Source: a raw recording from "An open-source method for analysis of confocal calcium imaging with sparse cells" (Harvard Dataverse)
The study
The authors propose a workflow using TrackMate, a Fiji plugin, to track sparse neurons in confocal calcium recordings and extract their fluorescence.

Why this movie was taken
It is one of three recordings with the same genotype and protocol, deposited as material for the method; there is no control recording, and it was not chosen for what it shows. It films the head of a live three-day-old Drosophila larva (Ir21a-Gal4>UAS-GCaMP6m), held in PBS between slide and coverslip. Green is the calcium indicator GCaMP6m in dorsal organ cool neurons (brighter means more calcium); the body outline and diffuse signal are probably autofluorescence. 62 frames, about 2.5 s apart, 0 to 152.5 s; scale unknown. Logged temperature (pairing inferred, alignment within about one frame): 26.6 C until 30 s (frame 13), cooled to 11.2 C by 60 s (frame 25), held at 10.0-11.1 C until 120 s (frame 49), then rewarmed to 24.1 C at 150 s (frame 61). Each frame is the mean of 16 z planes, so cells at different depths can overlap; smoothed, fixed contrast, gamma 0.75, some pixels clipped, no motion or bleaching correction.

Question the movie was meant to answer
Does fluorescence in the labelled neurons change during cooling, cold hold and rewarming, and if so when and in which cells, and do the cells move?

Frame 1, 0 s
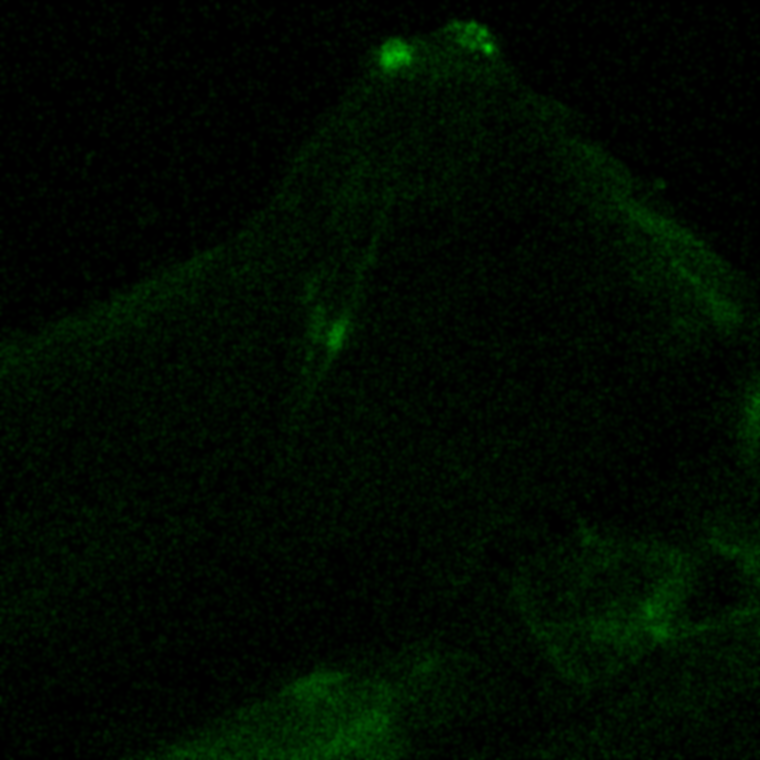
The larva's cool-sensing system is at warm rest, at a logged 26.6 C. Each of the paired dorsal organs at the front of the head has a ganglion of bipolar neurons, which in other work includes three cool cells (PMC4851551). Each cell sends a dendrite forward, ending in a 'dendritic bulb' inside the head rather than in the external organ (PMC4851551, PMC11459462), and an axon back to the brain. In those cells Ir21a acts with Ir25a and Ir93a (PMC8055001); cooling depolarises the neuron, calcium enters and firing rises, while warming reverses this. The larva uses these signals to steer toward comfortable temperatures.

Here one cell body behind the head tip holds modest GCaMP6m signal, with a thin process running forward, probably its dendrite, and a fainter one running back, probably its axon. A dimmer patch beside it may be a second cool cell, though depth averaging could merge neighbours. No matching cell body stands out on the other side. The brighter spots at the tip sit where the external sense organs lie and are probably autofluorescent cuticle, so they offer a comparison for neuronal changes.

One frame cannot say whether this signal is resting calcium or simply indicator abundance. Cooling, a cold hold and rewarming will test whether these neurons report temperature change, steady cold, or both.

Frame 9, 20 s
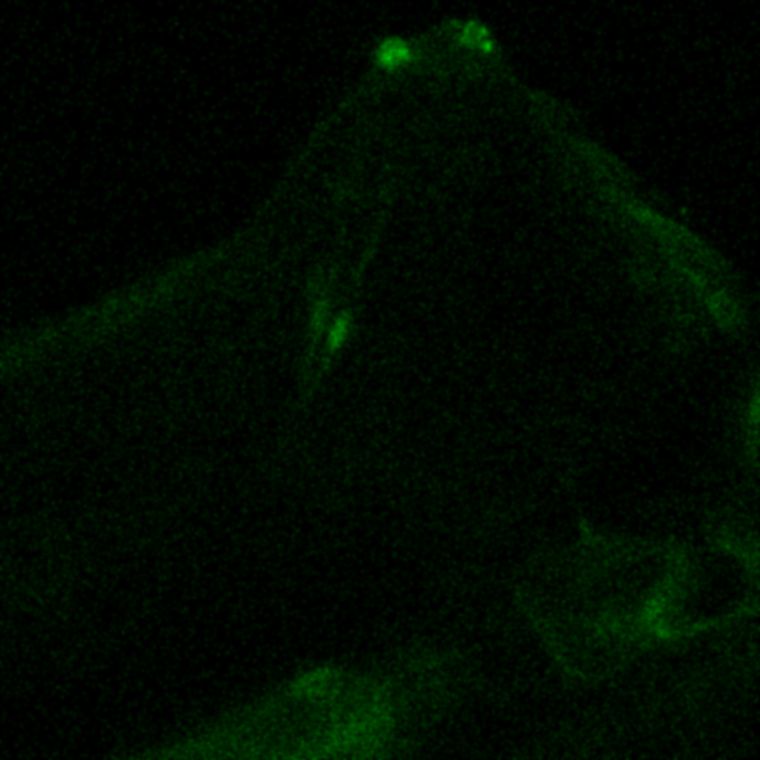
The cool cells are still at warm rest, with the logged temperature unchanged until 30 s. The brighter cell body keeps the same GCaMP6m signal throughout these 20 s, so no clear calcium transient breaks the baseline. With little drive from the cooling receptors, that is what a cool cell would be expected to do, although this indicator could miss sparse spiking. A steady baseline also means that bleaching is too slow to notice over this stretch.

The dimmer neighbour now looks more like a separate, elongated cell body lying alongside and slightly forward of the first, which strengthens the case for a second cool cell. It brightens slowly, by roughly a fifth since the start, before any cooling. Its companion does not follow, so a slight tilt or depth shift of the ganglion, or spontaneous activity, is more likely than a temperature response. A still fainter patch lies just ahead of it. In other work one of the three cool cells, the B type, is the most anterior (PMC11459462), so this could be that cell, but nothing here yet marks it as a neuron.

The cells move only slightly relative to the head tip, and the presumed autofluorescent tip spots stay bright. The coming cooling can therefore be judged against a fairly steady baseline.

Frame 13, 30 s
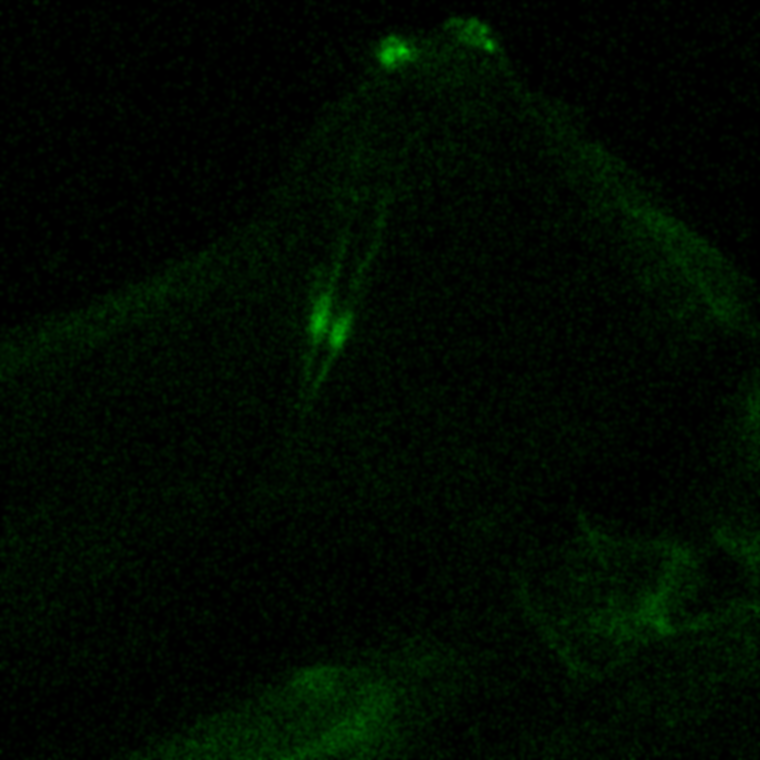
The cool cells appear to be starting to respond just as cooling begins. GCaMP6m signal in the first cell stays at baseline until 28 s, and the neighbour has only crept upward; then both rise within a single frame. The neighbour gains most, to more than twice its level one frame earlier, and now matches or slightly exceeds the first cell, which brightens by a bit under half. Its clear cell body and its own forward process make it convincing as a second bipolar cool cell. The axons and the part of each dendrite near the cell body also stand out more, while the far ends of the dendrites have not changed. Receptor current probably depolarises the whole neuron, but calcium is first seen to rise in and around the cell body, probably largely through voltage-gated channels there.

The log still reads 26.6 C at 30 s, but its alignment is good only to about one frame, so the first drop may already have reached the larva. In other work these cells respond to cooling of a few thousandths of a degree per second (PMC4851551), so such an early onset is plausible. The tip spots do not brighten, the diffuse tissue dims slightly and the cells barely move, which argues against a general signal gain, though one frame cannot exclude a small depth shift or spontaneous activity.

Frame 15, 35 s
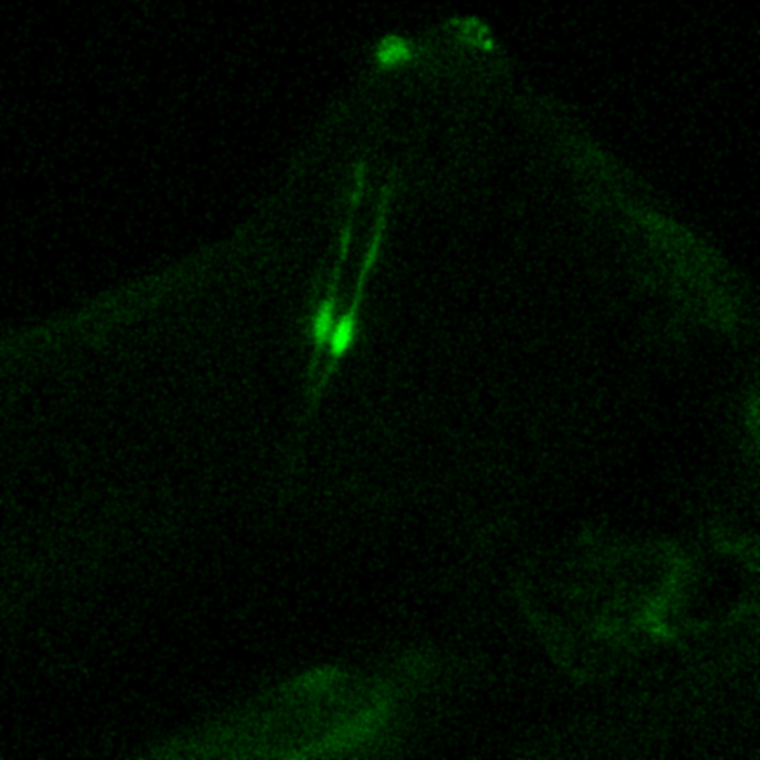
Both cool cells are now clearly responding to cooling, which strengthens the case that the rise at 30 s was a true onset. GCaMP6m signal climbs in both cell bodies by 32 s, fastest in the first cell, the one lying slightly farther back, which reaches about two and a half times its resting level and already edges ahead. By 35 s its core reaches the display ceiling, while its neighbour has gained only a little more. The neighbour's early lead was therefore brief. The two may differ in sensitivity, calcium channels or indicator level, or in how well the imaged depth captures them.

Both dendrites brighten over much of their length toward the dorsal organ, but their far ends lag: the cell bodies rose at 30 s, whereas the first cell's dendrite tip is only beginning to gain at 35 s. The axons gain little after 32 s. Cooling receptors are thought to act at the dendrite tips, so the visible calcium probably follows the voltage change, entering first through channels near the cell body, rather than spreading back from the tip as a calcium wave. A slight tilt could also affect which stretches show. The tip spots and diffuse tissue do not brighten to match, and the cells shift little, so a calcium rise remains the best explanation. At the average logged rate, cooling has covered only a few degrees.

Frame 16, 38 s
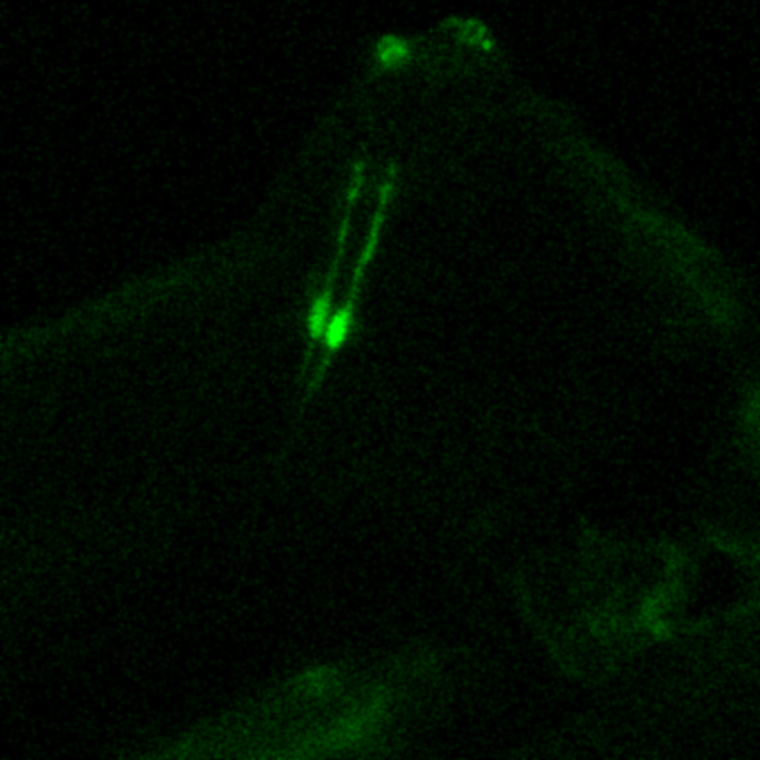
The cool cells' response has now reached the far ends of their dendrites as cooling continues. Both dendrites brighten out to their tips by 38 s, one to three frames after the cell bodies rose, and the first cell's gain is the larger. That fits calcium entry building up along the dendrite after the cell body, but a tilt could also bring this stretch into better view.

The first cell body is still gaining. GCaMP6m signal now fills much of it at the display ceiling, so the frames will underestimate any further rise there. Its neighbour stays about level, widening the difference between the two cells. Sustained receptor current, with repeated spiking, probably lets calcium enter the first cell faster than pumps clear it. The indicator's slow decay would add to this build-up.

Both cell bodies shift slightly forward together while the head tip barely moves. The ganglion is probably being carried by a small muscle contraction or tissue movement inside the head. One tip spot now looks more ring-like, so depth may have changed too. Even so, a depth change alone would not easily explain the first cell's continuing climb over successive frames.

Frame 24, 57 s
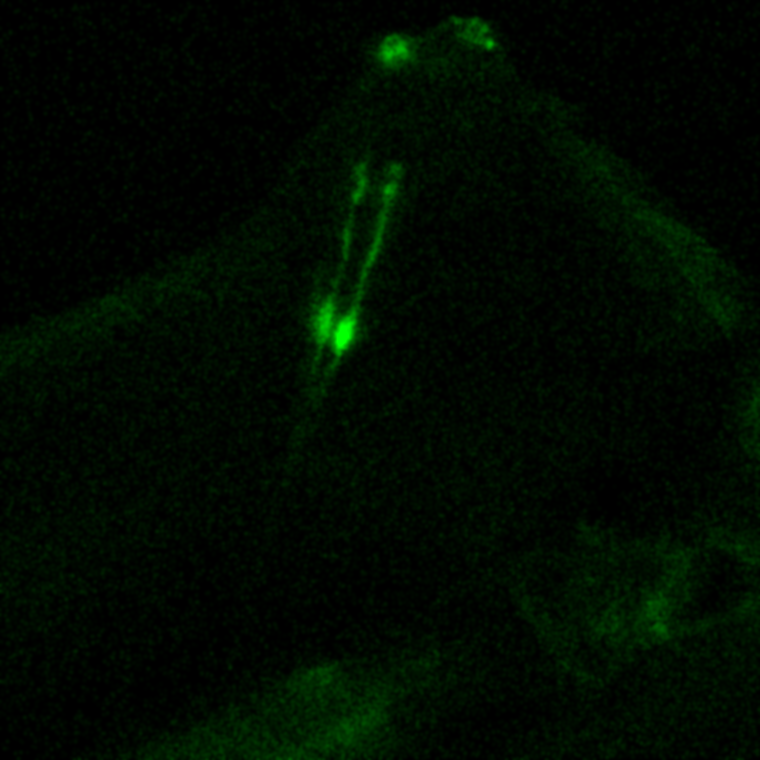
The cool cells have moved from a fast rise to a sustained response while the larva keeps cooling, from roughly 22 °C to 12 °C at the average logged rate. The first cell's clipped core has shrunk by a modest amount since 40 s, so its calcium remains high and may have eased slightly, though clipping hides most of the range. Continued cooling probably keeps the receptors driven, with calcium entry near balance with clearance. Cold could also slow pumps and indicator unbinding.

The neighbour, which is not clipped, stays well below the first cell and is slightly dimmer than at 38 s. That could be early adaptation, or a depth shift. The faint patch along its outer, forward side was already there at warm rest and has not clearly brightened, so if it is a third cool cell it shows no obvious response here.

Both dendrites stay bright and end in small swellings short of the head tip, probably the dendritic bulbs described for these cells in other work (PMC4851551). The cell bodies hold their place until 55 s, then step backward and slightly toward the midline in a single frame, by a small fraction of a cell length. The swellings move partly with them and the head tip does not, which fits a brief tissue movement.

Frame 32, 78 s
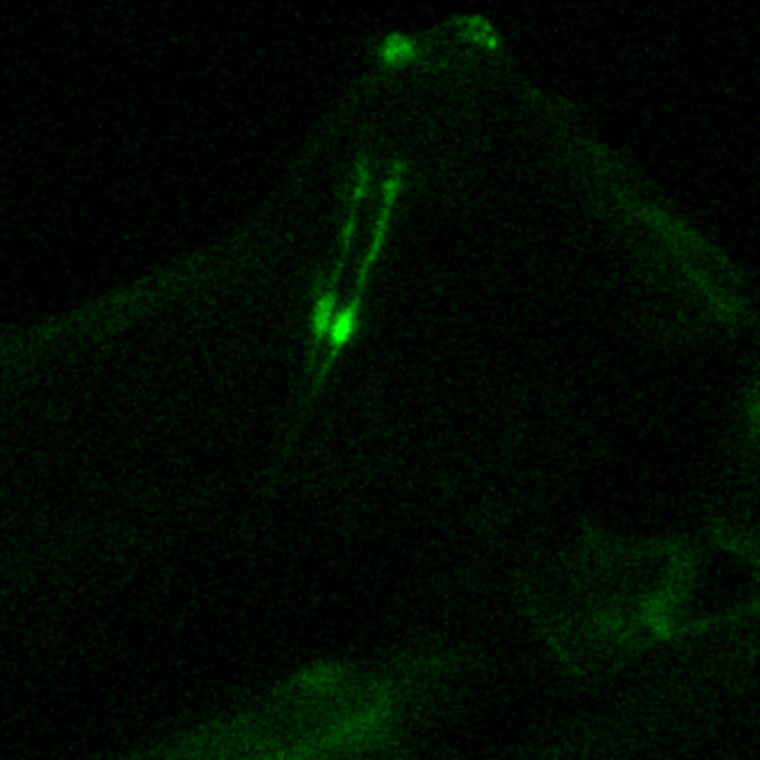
The cool cells stay active into the cold hold: about 18 s after fast cooling ended near 11 °C, neither has returned to its warm baseline. In adult flies receptors of the same family form a sensor for temperature change, but in larval cool cells held at constant cool for a minute GCaMP6m fell only subtly (PMC8055001), and these cells behave like that. The first cell's clipped core shrinks only slightly by 78 s, which could be early adaptation, but clipping could hide more. Residual receptor current could sustain calcium, or slow clearance and slow indicator unbinding in the cold could prolong an earlier rise.

The neighbour, which is not clipped, gives the clearer reading: it has drifted down by nearly a fifth since its peak at 38 s, so slow adaptation may already be under way, although bleaching or a slow depth change would look similar. The haze beside it does not resolve into a third cell.

The axons show no steady change. The cell bodies regain their forward position by 60 s and then hold it, so the backward step at 57 s was brief and the slow decline since then is not a product of movement within the plane.

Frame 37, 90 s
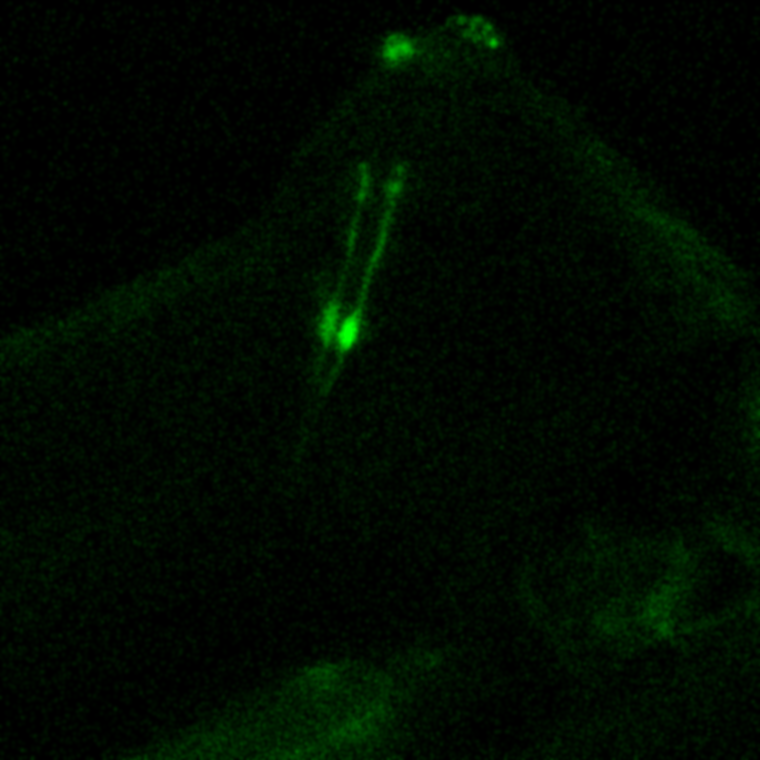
The cool cells remain active 30 s into the cold hold, with a slow decline rather than a prompt return to baseline. The neighbour has lost about a tenth more of its signal since 78 s, and the first cell's clipped core is smaller. Together with the decline already seen by 78 s, this makes gradual adaptation more plausible. As cooling drive falls away, calcium entry probably drops, while pumps slowed by the cold and slow indicator unbinding draw out the decay. A weak steady response to cold would also fit, and fluorescence alone cannot separate it from slow clearance.

The cell bodies step backward and toward the midline in the single frame at 90 s, much as they did at 57 s, and the dendritic bulbs move partly with them. The head tip stays still, so this is movement inside the head. The cell bodies' brightness hardly changes across the step, so it does not explain the decline of the preceding frames, though parts of the dendrites and axons dim in that frame and may have left the sharpest depth. The axons otherwise show no trend, so calcium spreading along them is still not supported.

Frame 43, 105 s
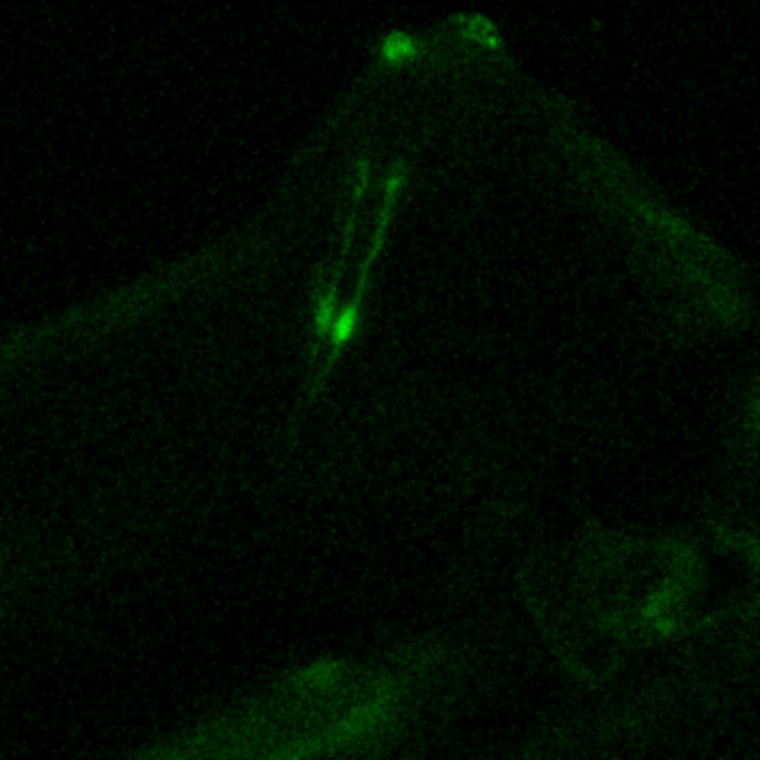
The cool cells' calcium is now declining more clearly, 45 s into the cold hold, which strengthens the case for slow adaptation to steady cold. From about 90 s the fall steepens in both cells. By 105 s none of the first cell's core remains at the display ceiling, so clipping no longer hides its level, and the neighbour has lost about a quarter of its signal in 15 s. Both dendrite shafts dim too, by about a fifth or more, and the dendritic bulbs less. Neither cell has returned to warm baseline. Receptor current has probably weakened without further cooling, letting calcium clearance gain on entry.

The tip spots and diffuse tissue do not dim to match, which argues against a general loss of signal. Even so, bleaching of the indicator could contribute, though none was evident during warm rest, when the cells were dimmer. The cell bodies moved back forward at 92 s and have stayed nearly still since, so movement within the plane does not track the fall; a slow depth change is harder to exclude. The faint patch ahead of the neighbour keeps its level while the neighbour dims, so it stands out more without becoming active, and no dendrite or response identifies it as a third cool cell.

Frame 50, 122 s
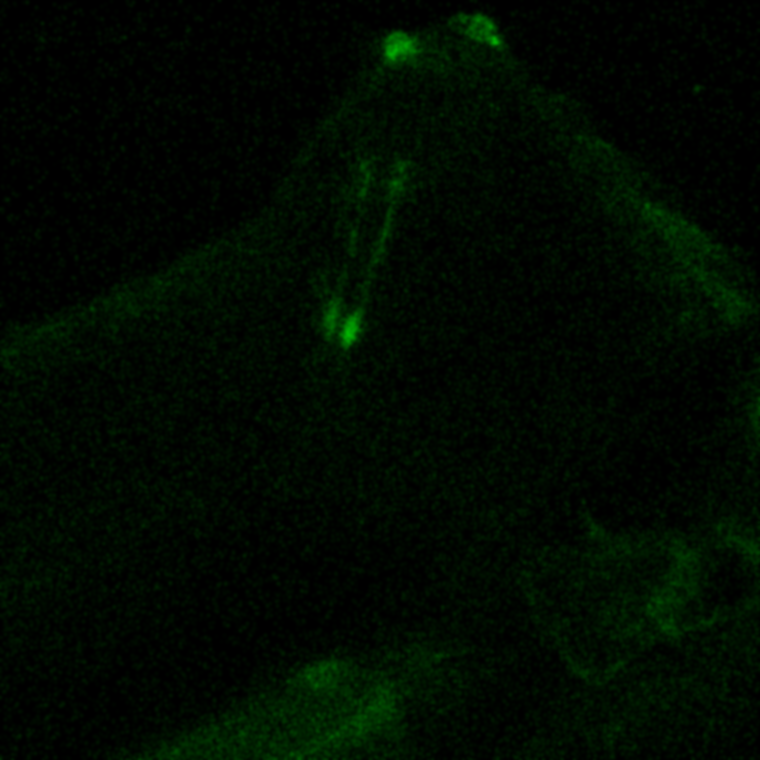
The cool cells appear to be switching off just as rewarming begins. Both hold elevated GCaMP6m signal through 120 s, with only about a tenth lost since 105 s, so the decline noted then had slowed. Within one frame, by 122 s, both cell bodies lose about a third of their signal, the dendrite shafts dim and the axons almost disappear; the dendritic bulbs fade least. Warming probably closes the Ir21a-dependent receptors, so the neurons repolarise, calcium entry stops and clearance takes over. In other work these cells' fluorescence also dropped rapidly on warming after a one-minute cool hold (PMC8055001).

At the average logged rate, the preparation has warmed only about 1 °C. A calcium fall this fast while still cold would weaken my suggestion that slow clearance or unbinding sustained the hold signal, and favour continuing receptor drive. Gradual bleaching would not explain such a step.

The tip spots stay bright. The cell bodies step backward and toward the midline in that same frame, but steps of the same size at 57 and 90 s left the cell bodies' brightness almost unchanged, so movement is a weak explanation for this loss. Further frames must show whether the dimming persists.

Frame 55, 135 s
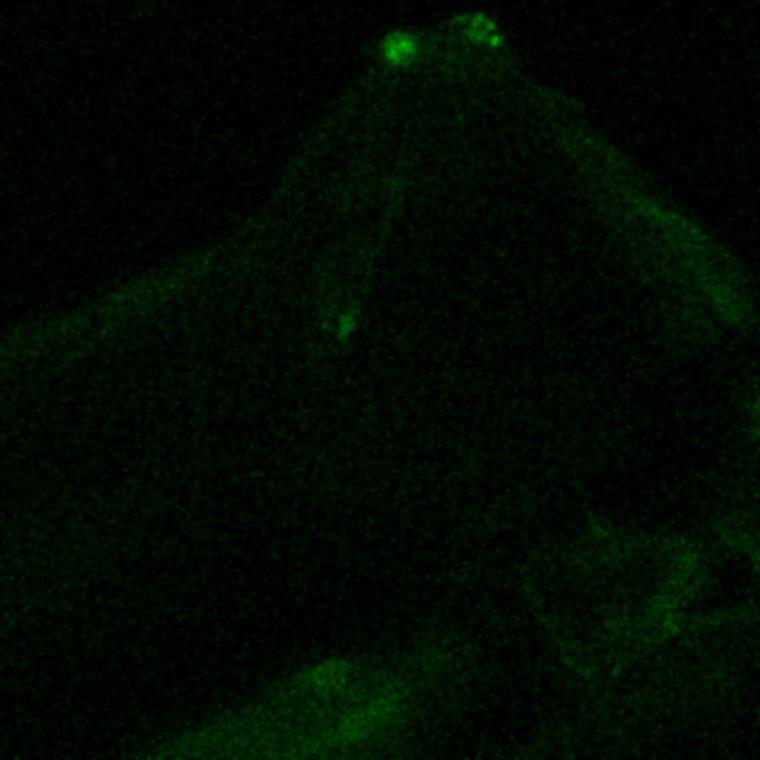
The cool cells are shutting off as warming continues, so the drop at 122 s was a true offset. The neighbour's GCaMP6m signal is back near its warm starting level by 125 s, a faint blur. The first cell dims over several frames, reaches its starting level by about 128 s and has dropped below it by 132 s, then changes little to 135 s. Both dendrites fade too, the first cell's bulb lasting longest. Warming probably closes the receptors and halts calcium entry, while pumps that speed up with temperature clear what remains.

The first cell thus reaches its 26.6 °C starting level when the log suggests only about 14 °C, and the larva is near 17-18 °C by 135 s. The first cell was strongly active when it passed through that range during cooling, so these cells cannot be reporting absolute temperature alone; the direction of change matters, perhaps together with adaptation during the hold. Slow indicator kinetics would exaggerate the difference in the opposite direction, keeping signal high now.

The tip spots stay bright and the cell bodies, back in their earlier position by 125 s, do not regain their signal, so the step at 122 s does not explain the fall. Indicator bleaching or its own temperature dependence may deepen the dimming.

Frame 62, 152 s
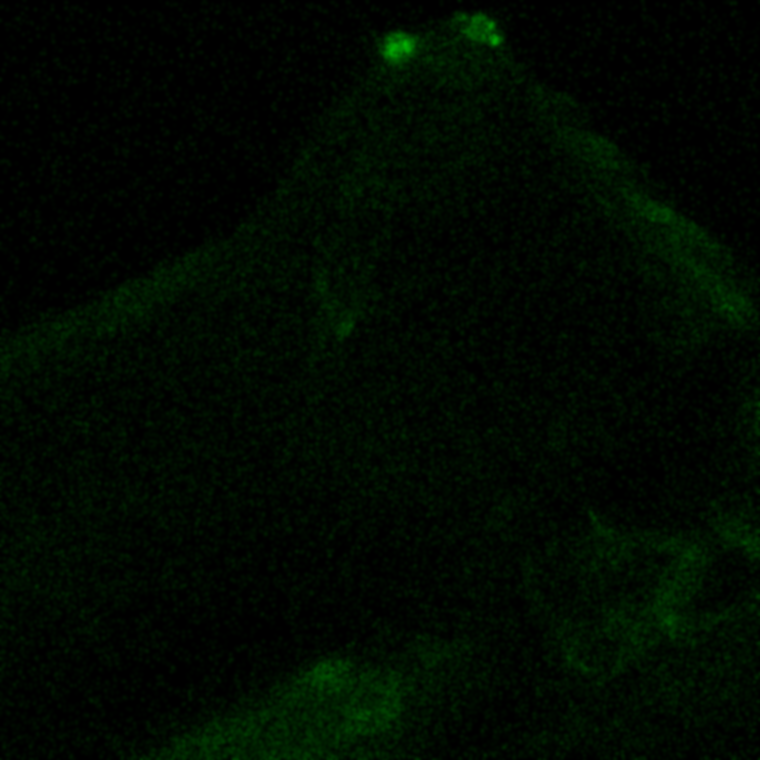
The cool cells have finished shutting down by the end of rewarming, with the log at 24.1 °C at 150 s. The first cell's GCaMP6m signal drifts down a little further between 135 and 145 s, then changes little. Its dendrite is lost in the background by about 145 s. The neighbour is barely distinguishable, and the faint streak on its side is partly the dim patch ahead of it, which has kept nearly the level it had at the start. With the receptors probably closed, calcium clearance is largely complete.

Both cells now sit at roughly a third of their signal at the warm start, even though the larva is slightly cooler. In other work on these cells, warming after a cool hold brought fluorescence back to the pre-stimulus level (PMC8055001), so this looks like an undershoot. Rising temperature could hold the receptors shut more firmly than steady warmth does; bleaching, a depth change or the indicator's temperature dependence could also lower the signal, and a longer warm recording would be needed to tell.

The tip spots stay bright and the cell bodies hardly move, so motion explains little of this fade. Overall, both cells respond to cooling, stay active through the cold hold with a slow decline, and switch off on rewarming; a third responding cell remains unconfirmed.

